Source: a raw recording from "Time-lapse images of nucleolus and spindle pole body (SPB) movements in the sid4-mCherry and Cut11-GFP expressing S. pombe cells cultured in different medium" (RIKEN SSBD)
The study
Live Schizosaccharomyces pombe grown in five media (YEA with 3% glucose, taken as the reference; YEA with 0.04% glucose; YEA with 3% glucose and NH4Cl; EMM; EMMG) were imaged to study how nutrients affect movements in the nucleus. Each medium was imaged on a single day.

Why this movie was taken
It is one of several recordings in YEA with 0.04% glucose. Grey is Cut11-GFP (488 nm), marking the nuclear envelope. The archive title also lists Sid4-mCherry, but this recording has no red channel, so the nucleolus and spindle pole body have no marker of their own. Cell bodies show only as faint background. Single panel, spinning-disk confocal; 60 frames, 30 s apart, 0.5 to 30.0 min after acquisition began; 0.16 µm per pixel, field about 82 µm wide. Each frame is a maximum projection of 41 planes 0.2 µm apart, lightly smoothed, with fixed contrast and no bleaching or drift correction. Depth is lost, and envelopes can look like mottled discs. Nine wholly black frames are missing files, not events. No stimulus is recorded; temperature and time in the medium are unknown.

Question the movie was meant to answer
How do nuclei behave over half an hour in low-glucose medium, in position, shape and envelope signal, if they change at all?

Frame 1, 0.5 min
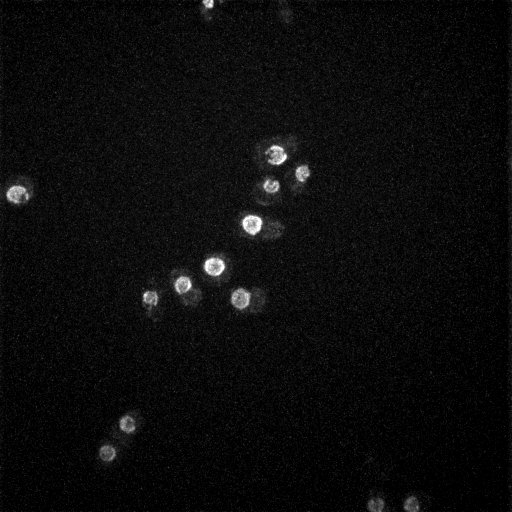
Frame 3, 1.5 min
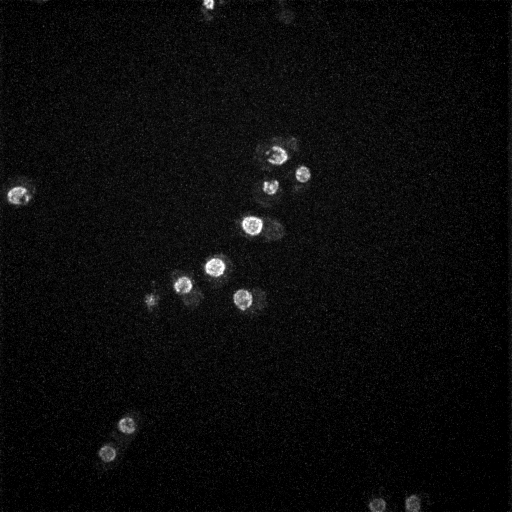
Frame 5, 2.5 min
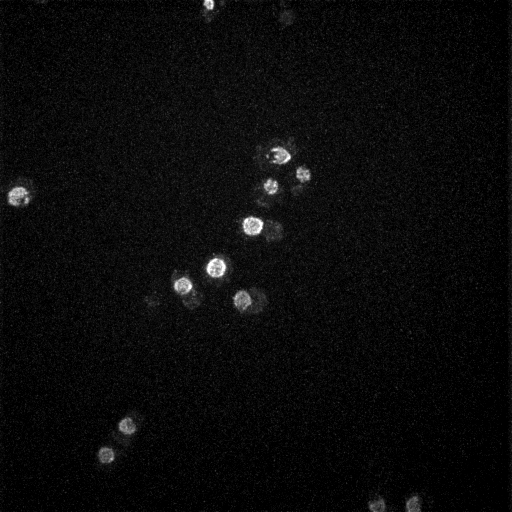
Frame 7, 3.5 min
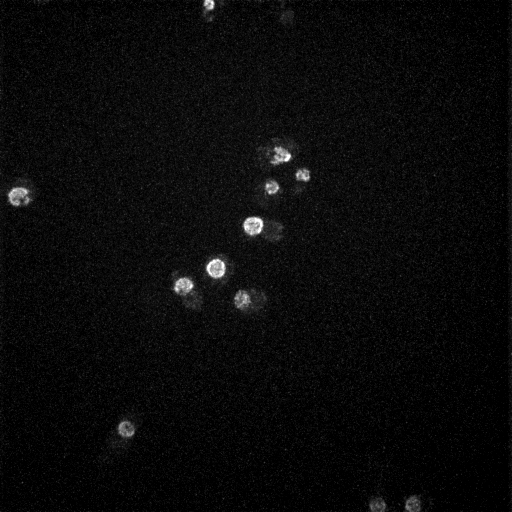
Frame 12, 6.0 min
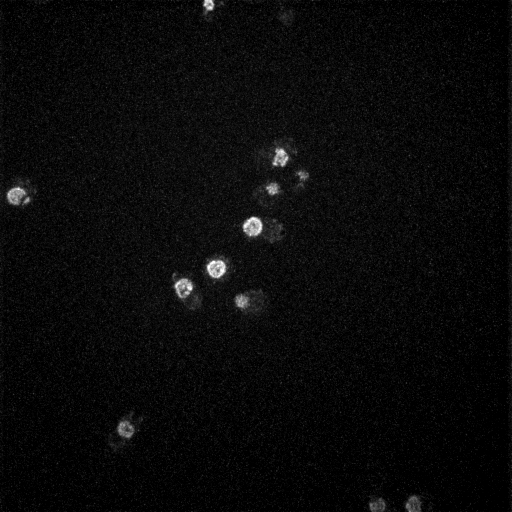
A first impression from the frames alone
A broad pore-poor face keeps its direction for half an hour while the outline is repeatedly remodelled. Frames show: the Cut11 rim is open or dark on the same flank at 0.5, 2.5, 14.5, 25.0 and 30.0 min, while the envelope passes through pointed, ragged, rounded, lobed, oval and notched outlines. Established: pores are sparser over the nucleolus, and the pore-excluded zone at the spindle pole body is far narrower than this face. Inference: the nucleus rocks but does not turn over, so something holds its orientation, such as a nucleolus-side tether, an organelle contact (a nucleus-vacuole-like junction or a pressing vacuole) or pore clustering. The contrast seems stronger than a nucleolus alone usually gives, so a low-glucose change in pore distribution or an organelle contact is possible. It is one nucleus, with neither structure marked.

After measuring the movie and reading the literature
Dim side of yeast nucleus stays put
One side of a fission yeast nucleus stays poor in nuclear-pore signal and faces roughly the same way for half an hour, but similar sides occur in sugar-rich cells, where they usually lie beside a red-marked body that is probably the nucleolus, so low sugar need not be the cause.

What lies under the dim side of this nucleus cannot be tested here: nothing marks its nucleolus or vacuoles, and there are no z-slices. What is seen is one nucleus whose Cut11-GFP rim is dim or open on the left to upper left for half an hour. In 47 of 51 usable frames the dim direction is within 45 degrees of its mean. Its wandering levels off, so the nucleus rocks without visibly turning over. The measure depends on the chosen centre, and a 2-pixel shift right reverses it, but the gap is plain by eye.

Projection could mislead. Simulated nuclei with evenly scattered pores, projected the same way, often show one dim side by chance, more so when cut by the stack edge. They do not share a direction, so only the persistence stands. Several neighbours dim with this nucleus early on, which suggests partial loss from the stack. Its area follows this, so some apparent remodelling is probably artefact; roundness does not, so some deformation is likely real.

Persistence is not peculiar to low glucose. A well-held dim side (resultant 0.7 or more) occurs in 15 of 24 measured nuclei in three low-glucose movies, 29 of 56 in two 3% glucose movies and 7 of 12 in one EMM movie. It is common, not universal.

In 3% glucose a red marker, probably nucleolar, gives a landmark. Where it sits off-centre, the dim side lies within 45 degrees of it in 27 of 35 and 12 of 21 nuclei, more than chance and robust to centre errors. One such nucleus has the same open outline, with the red body in the gap. Against this, 8 of those 56 are more than 90 degrees off, alignment is poorer when the body is central, and EMM gives only 5 of 10, with its two strongest nuclei pointing away.

Low glucose does not deepen the contrast: modulation does not differ, and the dark-to-bright ratio shows slightly less contrast.

The nearest paper opened, PMC8967992, reports about 20% fewer pores over the nucleolus. In simulation that alone is too weak to hold direction as firmly as here, so a stable pore pattern or another cause must contribute. I therefore put the nucleolus-facing envelope at about 65%, a chance sparse patch on a non-rolling nucleus at 15%, a pressing organelle at 8%, truncation at 7% and a low-glucose change at 3%. No tether was tested. All that is left as new is the half-hour persistence. No source paper was found.

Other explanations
1. Chance sparse patch in a stable pore pattern on a nucleus that does not roll, about 0.15. For: uniform pores alone give modulation 0.12 (95th percentile 0.26). Against: 3% alignment with the red body shows dark sides are not random there. Not tested in A.
2. Pressing vacuole or nucleus-vacuole-type contact, about 0.08. For: deep notch and speck in A; far-left nucleus H has a dark pocket with a bright outer arc. Against: a similar shape surrounds the red body in 3% glucose. No marker here.
3. Stack-edge truncation plus projection, about 0.07 for the dark side. For: A, B, C, G dim together; simulated truncation raises modulation to 0.16-0.20. Against: it gives no shared direction (R 0.04-0.05); the face is dark at frames 1-5 and after recovery at 51-60; modulation hardly follows the dimming (r 0.22). An obliquely placed or tilted dim patch was not simulated.
4. Low-glucose pore redistribution, about 0.03. Against: modulation is not greater. The dark/bright ratio differs the other way (0.564 against 0.513, p 0.034), meaning less contrast in low glucose. One day per medium and contrast set per movie limit this test.
5. SPB exclusion zone, about 0.02: about 200 nm wide, while about 75 deg of A's rim is below 0.65.

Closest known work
PMC8967992 (Varberg et al. 2022; passages opened): nearest. Same: S. pombe pore density is reduced (about 20%) over the nucleolus-facing envelope; SPB exclusion zone about 200 nm. Differs: the passages read show no half-hour tracking of that side and no 0.04% glucose. Left as new: only that a dim side can hold its direction for 30 min, seen here without a marker in A.
PMC1993828 (passages opened): vesicle-like model of nuclear shape; no persistent pore-poor side in those passages.
PMC8015250, PMC6829894, PMC7610967 (listings only, not opened): nuclear movement, nuclear mechanics, nucleus-vacuole junctions.

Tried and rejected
First crops were centred on neighbour B and redone on A.
B's dark face shifts gradually late in the movie.
Shifted centre reverses A's angle, so the two-colour test was rerun with jittered and combined centres.
Greater low-glucose contrast: rejected.
Shared optical direction: not supported, as A, H and I face 155, -50 and 0 deg; but D, E and F all face about -80 to -100, so a weak shared bias there is possible.
EMM alignment: not established.
Contrast depth as evidence of a special face: dropped after simulation.
Counts differ slightly between calls (3YEA_field8: 19, 20 or 21) with how frames lacking a red reading were averaged and which frames were sampled.

